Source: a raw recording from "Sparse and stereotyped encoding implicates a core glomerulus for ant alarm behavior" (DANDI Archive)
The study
The authors image odour-evoked calcium responses in the antennal lobe, the brain's first smell centre, of living clonal raider ants (Ooceraea biroi), to ask how alarm pheromones are represented across its glomeruli and how alike this is between individuals. The collection covers alarm pheromones, general odorants and a paraffin oil control.

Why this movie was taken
It is one recording of many, not chosen for what it shows; this ant was also recorded in other trials. A worker 91-98 days into adulthood, with GCaMP6s in olfactory sensory neurons (ObirOrco-QF2, 15xQUAS-GCaMP6s), received the alarm pheromone 4-methyl-3-heptanone (12%) from 2.3 to 7.3 s. Right antennal lobe; up is lateral, right is anterior (the picture may be rotated or mirrored). Left panel: fluorescence, brighter when calcium rises in the axons. Right panel: rise over the first two volumes, black 0% or less to white +150%; falls are not shown. Two-photon, 40 volumes, 0.83 per second, 0 to 47.18 s. Each frame is a maximum projection of 8 planes 15 µm apart (35-140 µm deep), so depth is lost. Pixels 0.385 µm. Sideways shifts were corrected per plane; remaining movement or depth drift can cause speckle, patches or bright edges on the right. Bleaching was not corrected.

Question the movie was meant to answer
Does fluorescence in the antennal lobe change around the odour period, and if so where, when and for how long?

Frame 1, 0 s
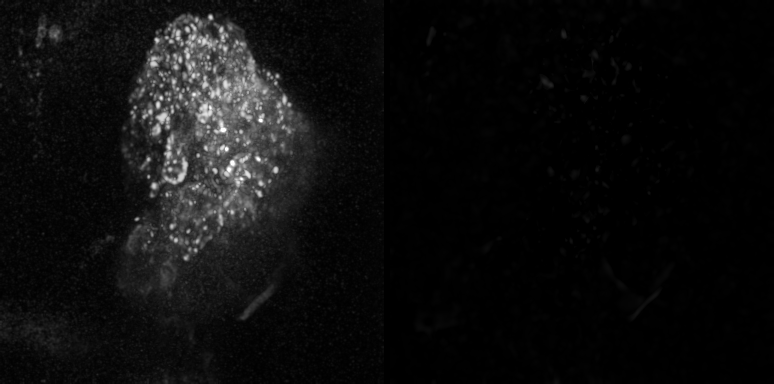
The antennal lobe is where axons of olfactory sensory neurons arrive from the antenna and sort into glomeruli. In insects generally, neurons expressing the same odorant receptor converge on the same glomerulus, and clonal raider ants have roughly 500 of them. A receptor opens together with its co-receptor Orco, the neuron fires, and calcium enters its axon terminals to drive transmitter release onto projection and local neurons. GCaMP6s is in the Orco-expressing sensory neurons, so this movie reads the lobe's input, not its output. The test is which glomeruli 4-methyl-3-heptanone recruits, and for how long. An alarm pheromone could engage a few dedicated channels or a broad set.

At 0 s the odour is still 2.3 s away and the axons are at rest. Their resting GCaMP fluorescence fills the lobe, strongest laterally and weaker in the rounded, glomerulus-like compartments at the medial end. Many bright puncta stud the neuropil; they are probably axonal swellings or aggregated indicator in this three-month-old worker, and standing brightness alone does not mean activity. The change map is almost black, as expected because this volume is part of its own baseline; its faint scattered specks fit noise or slight movement and form no glomerulus-shaped response.

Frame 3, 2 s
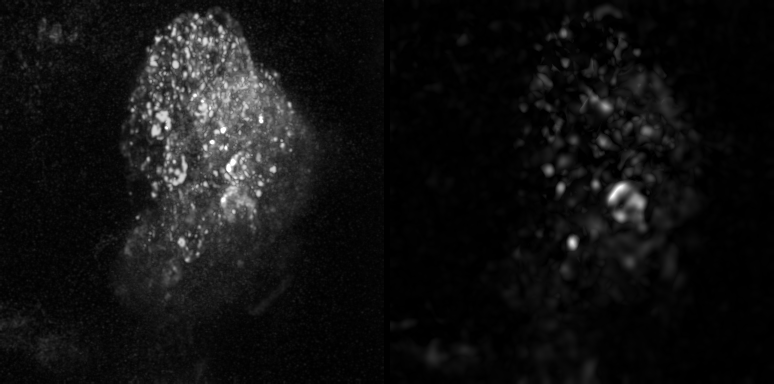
The brain has probably just shifted, so the bright patch that appears as the pheromone is switched on cannot yet be read as sensory input. This third volume falls at about 2.4 s, only about 0.1 s after 4-methyl-3-heptanone starts, and a compact, glomerulus-sized patch toward the medial, anterior part of the neuropil brightens by about 55%, in both raw fluorescence and the change map. Receptor–Orco channels can open fast enough, and a burst of spikes could fill converging terminals with calcium within one volume, but the odour must first reach the antenna. In a later study with the same preparation, the first five volumes were used as baseline because calcium responses were not usually detected in them (PMC11265976). The patch is uneven, with a bright crescent and smaller lobes, so it could be one glomerulus with a dimmer core or several neighbours overlapping in depth.

Puncta across the lobe change pattern in the same volume and the medial rod fades. Many small specks rise too, and the bright spot on the posterior side rises by more than the patch, which fits movement better than recruitment. Whether the patch persists or follows later movement will be the test.

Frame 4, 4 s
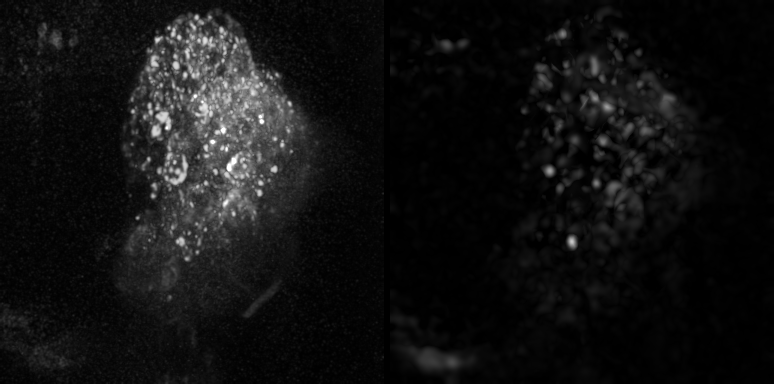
The anterior, medial patch has lost most of its brightness, from about 55% to 20%, although 4-methyl-3-heptanone is still being delivered, and the brain moving back toward its starting depth is the simplest reason. Only a faint crescent and rounded outline remain there one volume later. The medial rod has reappeared much as it was before the odour, while tissue outside the lobe now brightens, so depth is changing from volume to volume.

If the rise was a response instead, it was a brief onset burst whose firing dropped almost at once, perhaps through receptor adaptation or GABAergic inhibition of the terminals, which sharpens sensory input in flies (PMC4994068); neither can be seen here. Many specks, including the posterior spot, hold the same positions as before, so part of the shift has persisted while the patch faded; a lasting displacement alone would not explain the patch, but a momentary one could. The weak haze along the anterior, lateral margin is too diffuse to call a second glomerulus. No broad recruitment is visible.

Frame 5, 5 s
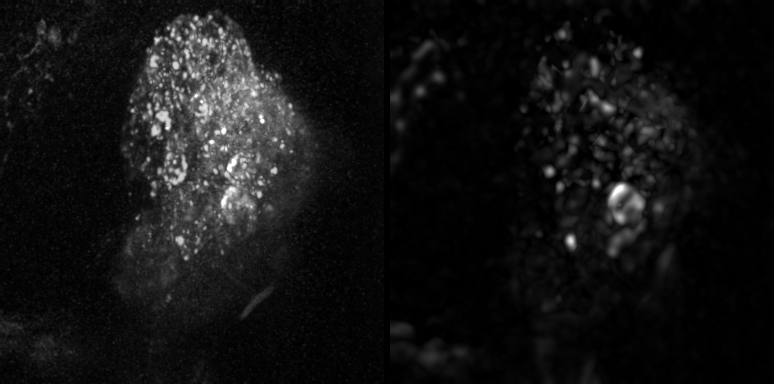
The anterior, medial patch is bright again at about 4.8 s, while 4-methyl-3-heptanone is still arriving, and both sensory input and movement could contribute. The rise returns at the same site, at about 60%, with the same lateral crescent and smaller lobes around a dimmer core, and a weaker elongated band lies just medial to it, perhaps a neighbouring glomerulus. A loss of about two thirds and full recovery within two volumes is hard to explain as one onset burst, so the 4 s dip was probably the glomerulus slipping out of the sampled planes.

Movement is still occurring: the ring of bright puncta just lateral to the patch has lost part of its outline, and fibre-like tissue has appeared outside the lobe. The medial rod is nevertheless distinct while the patch is bright, so the two do not simply alternate. In another trial of this ant with the same odour, this area also brightened at about 4.8 s, which favours a local effect of the stimulus, though the ant could move at the same moment each time. Elsewhere the lobe shows only the earlier specks and a faint anterior haze, with no broad recruitment.

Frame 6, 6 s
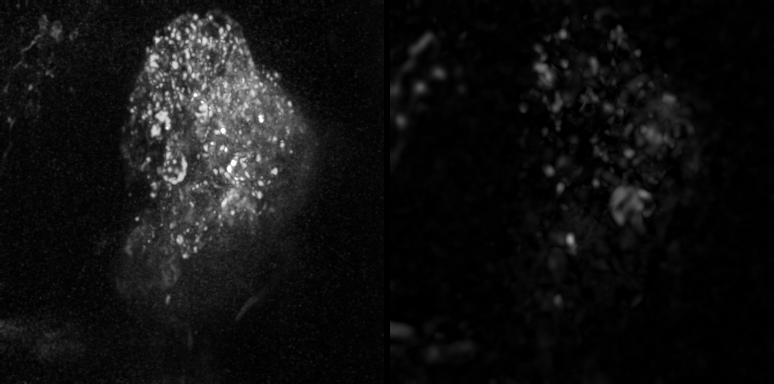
Sensory axons in the anterior, medial patch still hold raised calcium at about 6 s, with 4-methyl-3-heptanone still flowing, but the signal is clearly weaker than a volume ago. The bright lateral crescent has dulled to the level of the rest of the patch, and the elongated band medial to it has gone, so that possible neighbouring glomerulus is not supported as a sustained responder. Receptor adaptation or presynaptic inhibition could lower the input in this way.

Depth movement explains the change at least as well: the medial rod and the fibre-like tissue outside the lobe have faded again, the rounded compartments at the medial end are clearer, and the patch itself has changed shape. Its strength from volume to volume is therefore a poor measure of firing. Toward the anterior, lateral margin a diffuse haze has strengthened slightly, perhaps weak recruitment of other glomeruli, but it has no clear glomerular outline.

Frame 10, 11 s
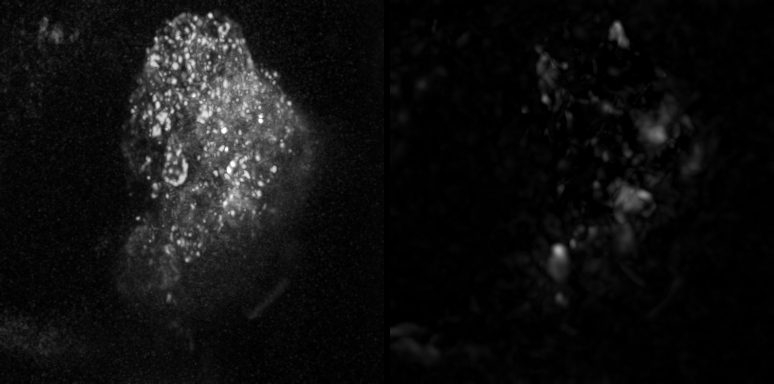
Sensory axons in several small areas of the lobe now brighten together, and they are better candidates for a pheromone response than the flickering patch. Between about 6 and 10 s, a spot condenses out of the anterior haze and reaches about 70%, an oval beside the medial compartments climbs steadily to nearly 60%, and weaker areas appear on the anterior margin and at the lateral tip. They begin several seconds after 4-methyl-3-heptanone is switched on and build over several volumes, as expected if odour accumulates at the antenna and calcium builds up in converging terminals. In another trial of this ant with the same odour, the same areas brightened over the same seconds; with 4-methyl-3-heptanol, imaged at a somewhat different depth, the anterior spot and oval did not. In related work, alarm pheromones likewise recruit only a few glomeruli (PMC11265976).

The anterior, medial patch brightens again as the odour ends at 7.3 s, then dims but remains visible at about 10.9 s, with its core now brighter than the lateral crescent. Lingering odour, continued firing or slow calcium clearance could hold these signals up after offset. A slow depth drift repeated in each trial is the main rival, since tissue outside the lobe still fluctuates.

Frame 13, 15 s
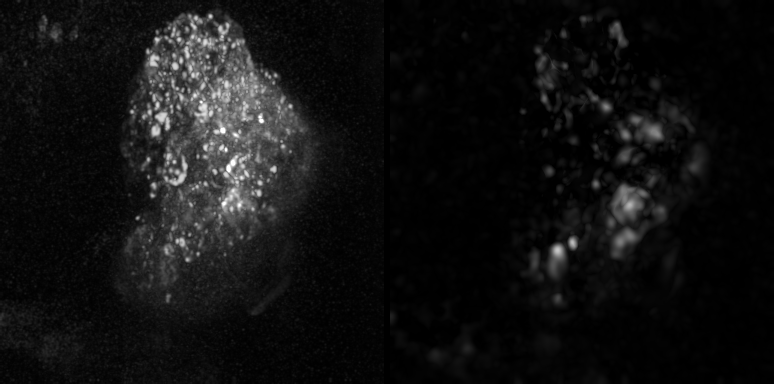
Calcium in the sensory axons of the anterior spot and of the oval beside the medial compartments probably stays raised, some 5 to 7 s after 4-methyl-3-heptanone ended. The oval reaches about 80% near 13 s and the anterior spot, now broken into several lobes, holds near 60%. The lateral tip has passed its peak but is still raised. Such slow time courses fit odour that clears gradually from the antenna, or prolonged firing, although a lasting displacement could also hold tissue in view.

The anterior, medial patch behaves differently. Its rise holds roughly level to about 13 s, then strengthens within one volume at about 14.5 s. Slow GCaMP6s decay can prolong a signal but cannot make it grow, so either calcium has entered the terminals again or tissue has moved. Movement looks likelier for this step: the rim on the medial side brightens most, the neighbour just medial to the patch reappears, the medial rod changes and specks multiply across the lobe. The patch may therefore combine a sustained response with a glomerulus that shifts in and out of the sampled planes.

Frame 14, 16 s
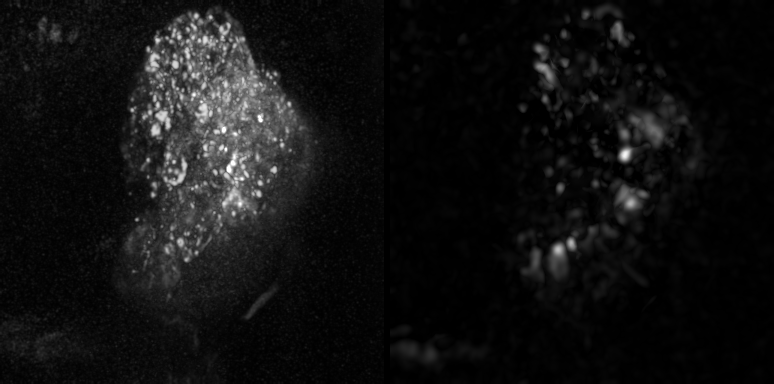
The brain has probably moved again, while the slower signals in the anterior spot and the oval largely persist. By about 15.7 s, more than 8 s after the pheromone ended, the anterior, medial patch has lost most of the late brightening around its rim. Its core remains as bright as a volume ago, and the neighbour just medial to it has vanished. Calcium clearance would be expected to dim rim and core together, so a change of depth explains this better. The medial rod has also brightened and changed position, the rounded medial compartments are clearer, and tissue outside the lobe has brightened.

A compact spot just lateral to the patch jumps within this volume to become the strongest rise. At roughly 4 µm across, against about 13 µm for the patch, it is the size of an axonal swelling and not of a glomerulus. It could have moved into view, or its own calcium may have risen locally; one volume cannot tell. The anterior spot has blurred into haze but its level has fallen only slightly, and the oval stays at about 70%, as a lingering response or a lasting displacement would leave them.

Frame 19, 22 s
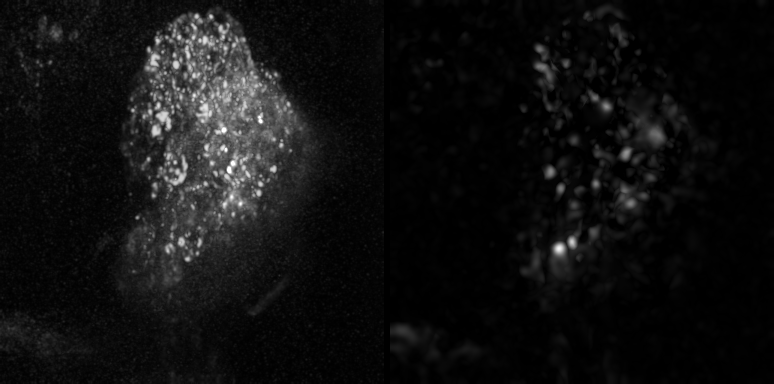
No new odour-driven input is evident, and the slower signals begin to separate from the movement. Between about 16 and 22 s, the anterior, medial patch strengthens, peaks near 18 s, fades, recovers near 21 s and fades again. These swings run opposite to the tissue outside the lobe, which is dark when the patch is strongest and brighter when it is weakest, while the neighbour medial to the patch appears only in the two strong volumes. The brain is probably moving repeatedly in depth, perhaps from muscle contraction or pumping of body fluid. The patch is nevertheless weaker at 22 s than at 16 s, two similar phases, so decaying calcium may lie underneath, though drift or bleaching could do the same.

Elsewhere the axons change more smoothly. The anterior margin and lateral tip fade toward rest, while the oval beside the medial compartments stays raised at about 70 to 90% and the anterior spot at about 45 to 55%. The small spot lateral to the patch declines gradually from its jump, through strong and weak phases of the patch alike. A local calcium rise in one axonal swelling fits that decay at least as well as displacement.

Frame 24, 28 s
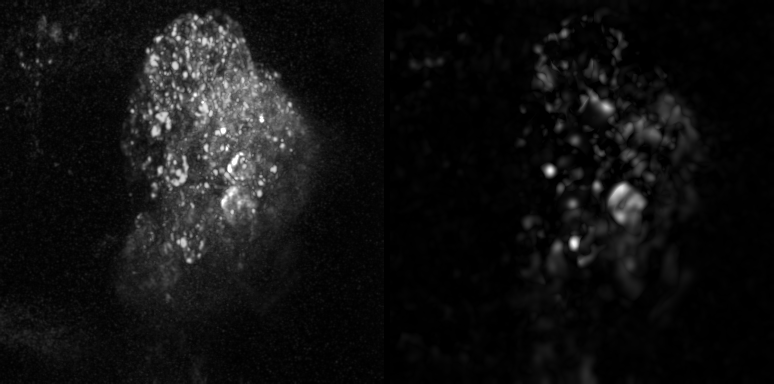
The anterior, medial patch stays weakly raised from 22 to about 27 s, then brightens abruptly within one volume at 28 s, some 20 s after the pheromone ended. The patch now shows a complete rounded outline with the lateral crescent around a dimmer core, the form described near odour onset, so it is probably the same glomerulus. A spontaneous burst in its converging sensory neurons could raise calcium this fast, but depth movement fits better: the medial rod vanishes in the same volume, the compartments at the medial end blur, tissue outside the lobe shifts, and one of two adjacent bright spots near the medial compartments, the oval, dims by nearly half while the other stays bright.

A strong rise without odour shows that movement alone could reproduce the onset form, so the early rises at this site are weak evidence for 4-methyl-3-heptanone input. It does not exclude a smaller, slower calcium rise beneath: in volumes with the rod in view the patch has been fading since about 17 s. The lateral tip and anterior margin are now close to rest, as spent responses would be. The anterior haze has spread slightly, and the spot within it has weakened.

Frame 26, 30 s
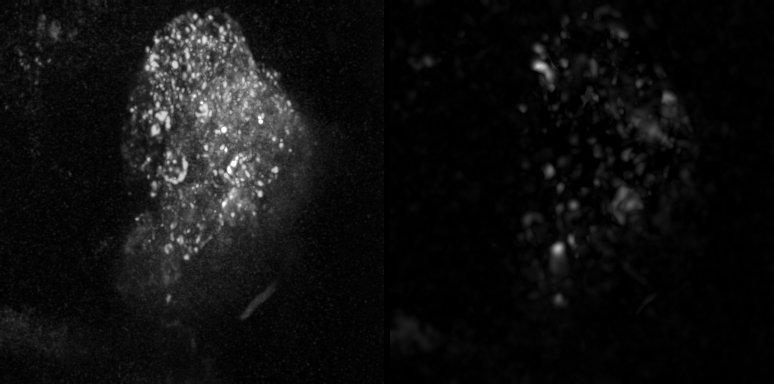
The anterior, medial patch gives up its late rise, and the brain probably settling back in depth explains this better than firing that stops. The patch dims only slightly by 29 s, then loses about half of its signal by 30 s, more than 22 s after the pheromone ended. GCaMP6s could fall this far in 1.2 s after a brief burst, so the speed alone does not decide.

The company it keeps does. The medial rod is faintly back at 29 s and distinct at 30 s, and the rounded medial compartments sharpen. Near those compartments the compact bright spot dims strongly while the oval beside it brightens. A spot deep in the lateral lobe also nearly disappears as another on its posterior edge strengthens. Such exchanges between neighbours fit tissue entering and leaving the sampled planes.

The patch keeps a weak outline. The oval, back at nearly 70% once the rod is in view, remains well above rest, so its dip at 28 s was probably displacement and its slow signal continues. No new glomerulus is recruited.

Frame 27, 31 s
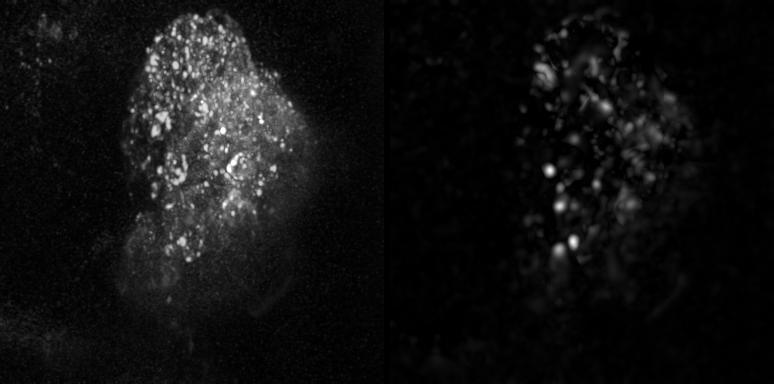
The brain has probably moved again, and this interval shows no glomerulus taking up new sensory input. About 24 s after the pheromone ended, compact rises strengthen or appear within one volume along the posterior side and in the lateral lobe. They are about 4 µm across, the size of single axonal swellings and much smaller than the anterior, medial patch. Beside the medial compartments, the small spot returns and the oval dims a little, reversing the last exchange. The anterior haze breaks into streaks and small blobs instead of resolving into a glomerulus, and the ring of puncta lateral to the patch regains its outline. One posterior swelling is newly bright, from under 20% to nearly 90%, and could carry its own calcium rise, but scattered firing would not redraw all these structures together.

The sensory axons of the patch hardly change even though the medial rod fades and shifts. Loss of the rod and brightening of the patch can therefore separate, so rod loss alone cannot dismiss the onset rise, although movement remains its main rival.

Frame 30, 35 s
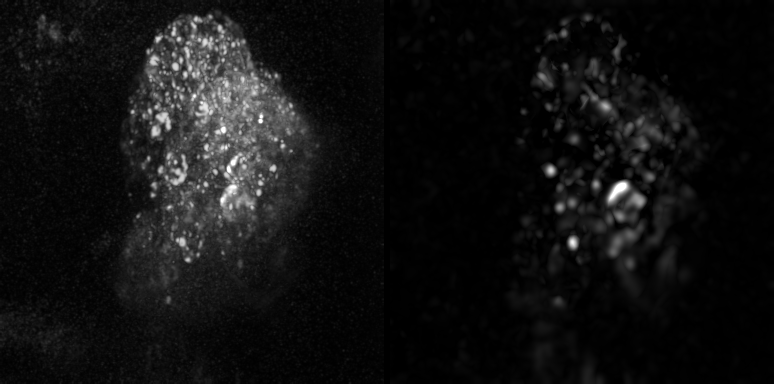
The sensory axons of the anterior, medial patch brighten again at about 35 s, nearly 28 s after the pheromone ended, and the brain moving back to a depth it has visited before explains this best. The patch stays weak through 34 s, then within one volume regains its bright lateral crescent and dimmer core, with the elongated band just medial to it.

The same set of changes seen at 28 s accompanies it: the medial rod, distinct at 33 s and faint at 34 s, is lost, the compartments at the medial end blur, and one of the two adjacent spots beside them vanishes while the other stays bright. With planes 15 µm apart, a glomerulus that is bright at rest could slip in and out of the sample this way. A spontaneous burst in its neurons remains possible, but would not remove the other structures. Because the onset form recurs without odour, the early rise cannot be securely assigned to 4-methyl-3-heptanone. The anterior haze still resolves into no glomerulus.

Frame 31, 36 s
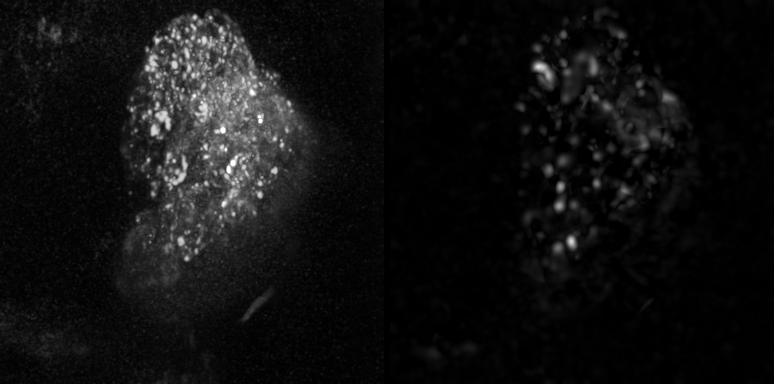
The anterior, medial patch loses almost all of its rise within one volume at about 36 s, and the brain slipping back toward its starting depth explains this better than firing that stops. The crescent falls by more than four fifths, steep for GCaMP6s, and only a small fragment of the patch remains among the resting puncta. The band medial to it goes too, while the medial rod and clear medial compartments return and the missing member of the adjacent pair of spots reappears.

Brightening elsewhere is equally piecemeal: a curved structure strengthens on the posterior side of the lateral lobe as a nearby deep spot fades, and the anterior haze shows faint ring-like outlines, perhaps edges of displaced glomeruli. None is convincing new sensory input.

Volumes with the rod in view offer a rough comparison at similar depth. In them the patch was near 20% at 4 s, about 40 to 50% from 8 to 17 s, about 30% from 24 to 30 s, and is now near 15%; only the bright volume at 4.8 s stands apart. A modest calcium rise that built up late in the odour and waned over tens of seconds would look like this, though slow drift could too.

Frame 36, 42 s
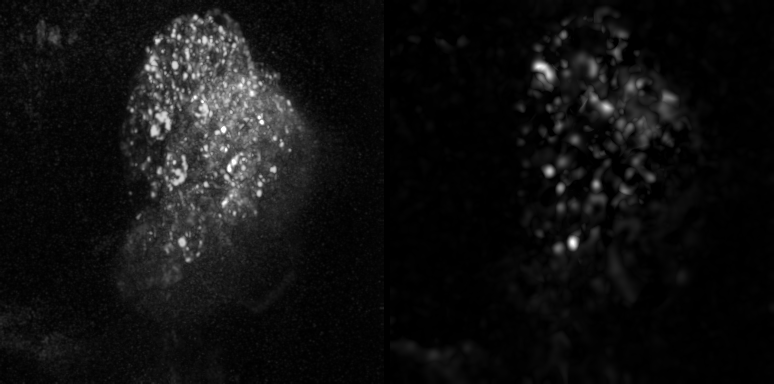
The sensory axons of the anterior, medial patch stay close to rest from 36 to 42 s, up to 35 s after the pheromone ended, and no glomerulus takes up clear new input. At about 41 s the patch regains a weak, uneven blob, but it fades within a volume and never forms the crescent and dimmer core seen near odour onset.

The brain probably keeps shifting by small amounts. A compact spot deep in the lateral lobe strengthens at 39 s, disappears at 40 s when the medial rod is sharp, and returns at 41 s as the rod weakens. The posterior spot and the curved lateral structure wax and wane in single volumes too, quicker than GCaMP6s usually clears. The patch remains weak even at 38, 39 and 42 s, when the rod is faint and displaced, so only some movements seem to expose it. Alternatively, its neurons fired during the earlier bright volumes and are quiet now. The anterior haze still shows no convincing glomerulus.

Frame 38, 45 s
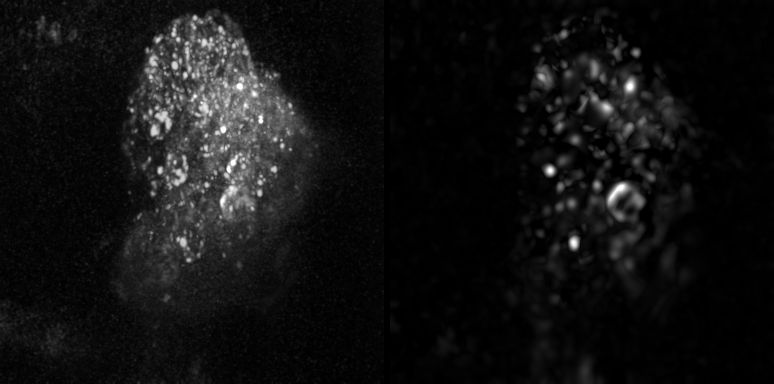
The anterior, medial patch brightens sharply again at about 45 s, more than 37 s after the pheromone ended, and the brain shifting in depth remains the best explanation. The patch shows only a faint outline at 44 s, then fills in within one volume as a nearly complete rim, brightest laterally, around a dimmer core. In honeybees, stained sensory axons branch mainly in the outer region of each glomerulus (PMC4148592), so this rim probably marks one glomerulus rather than several overlapping ones.

The familiar changes come with it: the medial rod, distinct at 44 s, is lost, the medial compartments blur, and one of the adjacent pair of spots fades while the other stays bright. The curved lateral structure also fades. My suggestion that the patch's neurons had fired earlier and gone quiet now looks weaker, although firing linked to the ant's own movements cannot be excluded.

A compact spot deep in the lateral lobe rises above 100% by 44 s and stays there while the patch and rod change. It is only about 4 to 5 µm across, so it is probably one axonal swelling with raised calcium or brought into view, and not a recruited glomerulus.

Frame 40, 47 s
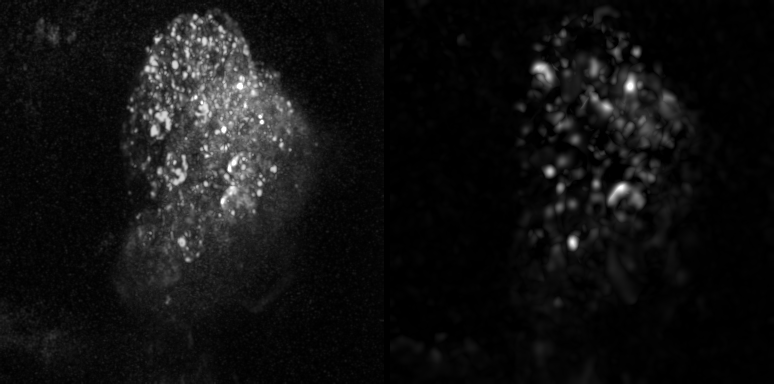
The anterior, medial patch loses much of its rise at 46 s and regains it at 47 s, almost 40 s after the pheromone ended. The lateral crescent returns, but the medial rim stays dim. The missing member of the adjacent spot pair strengthens at 46 s and weakens again at 47 s, so depth movement remains the likelier cause. Planes are sampled in turn, so a quick shift could affect some and not others; a spontaneous burst also remains possible. The deep lateral spot stays bright throughout.

Over the whole recording, two kinds of signal separate. The strong onset-like brightening of this patch recurs without odour together with movement, so it cannot be counted as a response. Slower rises in a few small areas, the anterior spot, the oval beside the medial compartments, the anterior margin and the lateral tip, began late in the odour and faded over the following 10 to 40 s; they recur in another trial of this ant with the same odour and are probably calcium entering the axons of a few glomeruli. The patch may share such a rise. No broad recruitment was visible, and the paraffin oil control would still be needed to exclude a drift repeated in each trial.

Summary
In the antennal lobe, axons of olfactory sensory neurons converge on glomeruli. Odour-driven spikes let calcium into their terminals, so GCaMP6s here reports sensory input, not the lobe's output. At rest, the axons fluoresced across the lobe, with many bright puncta. At about 2.4 s, just as 4-methyl-3-heptanone was switched on, one anterior, medial glomerulus-sized patch brightened while the whole lobe shifted. It faded at 4 s, returned at 4.8 s and kept fluctuating, with onset-like brightenings again at 28, 35, 45 and 47 s. Neighbouring spots, compartments and tissue outside the lobe often changed in the same volumes, so the brain probably moved repeatedly in depth, bringing this glomerulus in and out of the sampled planes. Slower signals were steadier. From about 6 s, an anterior spot, an oval beside the medial compartments, the anterior margin and the lateral tip brightened over several volumes. The margin, tip and anterior spot peaked near 8 to 10 s, and the oval stayed high from about 13 to 25 s. The margin and tip were near rest by 28 s; the anterior spot and oval faded more slowly.

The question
Yes, probably, in a few small areas. The best candidates are the anterior spot (about 70% at its peak), the oval (about 80 to 90%), and weaker rises at the lateral tip and anterior margin. They began about 3 to 6 s after onset and outlasted the odour by 10 to 40 s. The same areas followed nearly the same course in another trial of this ant with the same odour; the anterior spot and oval did not rise with 4-methyl-3-heptanol, imaged at a somewhat different depth. Few responding glomeruli agree with related work, which found a median of two for this pheromone in two-month-old ants, at 3 and 48% odour (PMC11265976). The anterior, medial patch is uncertain: its sharp rises recur without odour, but volumes with the medial rod in view suggest a modest rise, about 40 to 50% from 8 to 17 s and near 15% by 36 s. A slow drift repeated in each trial is not excluded without the paraffin oil control. Weak responses elsewhere could be missed; broad recruitment was not seen.

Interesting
1. The slow rises lasted far longer than the 5 s odour. Odour may linger at the antenna, the neurons may keep firing, or calcium may clear slowly. Fairly sure of the time course, less of the cause; recording spikes from the antenna while measuring odour concentration there would separate them.

2. The patch's late brightenings, at 28, 35 and 45 s, show a bright rim around a dim core, as expected if sensory terminals crowd the outer part of a glomerulus, as in honeybees (PMC4148592). In the 4-methyl-3-heptanol trial this glomerulus was already bright before any odour, so it can shine at rest and slip into view. Movement is likely; its source is a guess. Imaging a calcium-insensitive marker alongside, while filming the ant, would test it.

3. Single puncta, about 4 µm across, sometimes jump within one volume and then fade over many seconds (lateral to the patch at 16 s; on the posterior side at 31 s). They could be local calcium rises in single axonal swellings, or displaced puncta. Their steps are clear, their cause uncertain; finer z-steps with a second, calcium-insensitive label would decide.

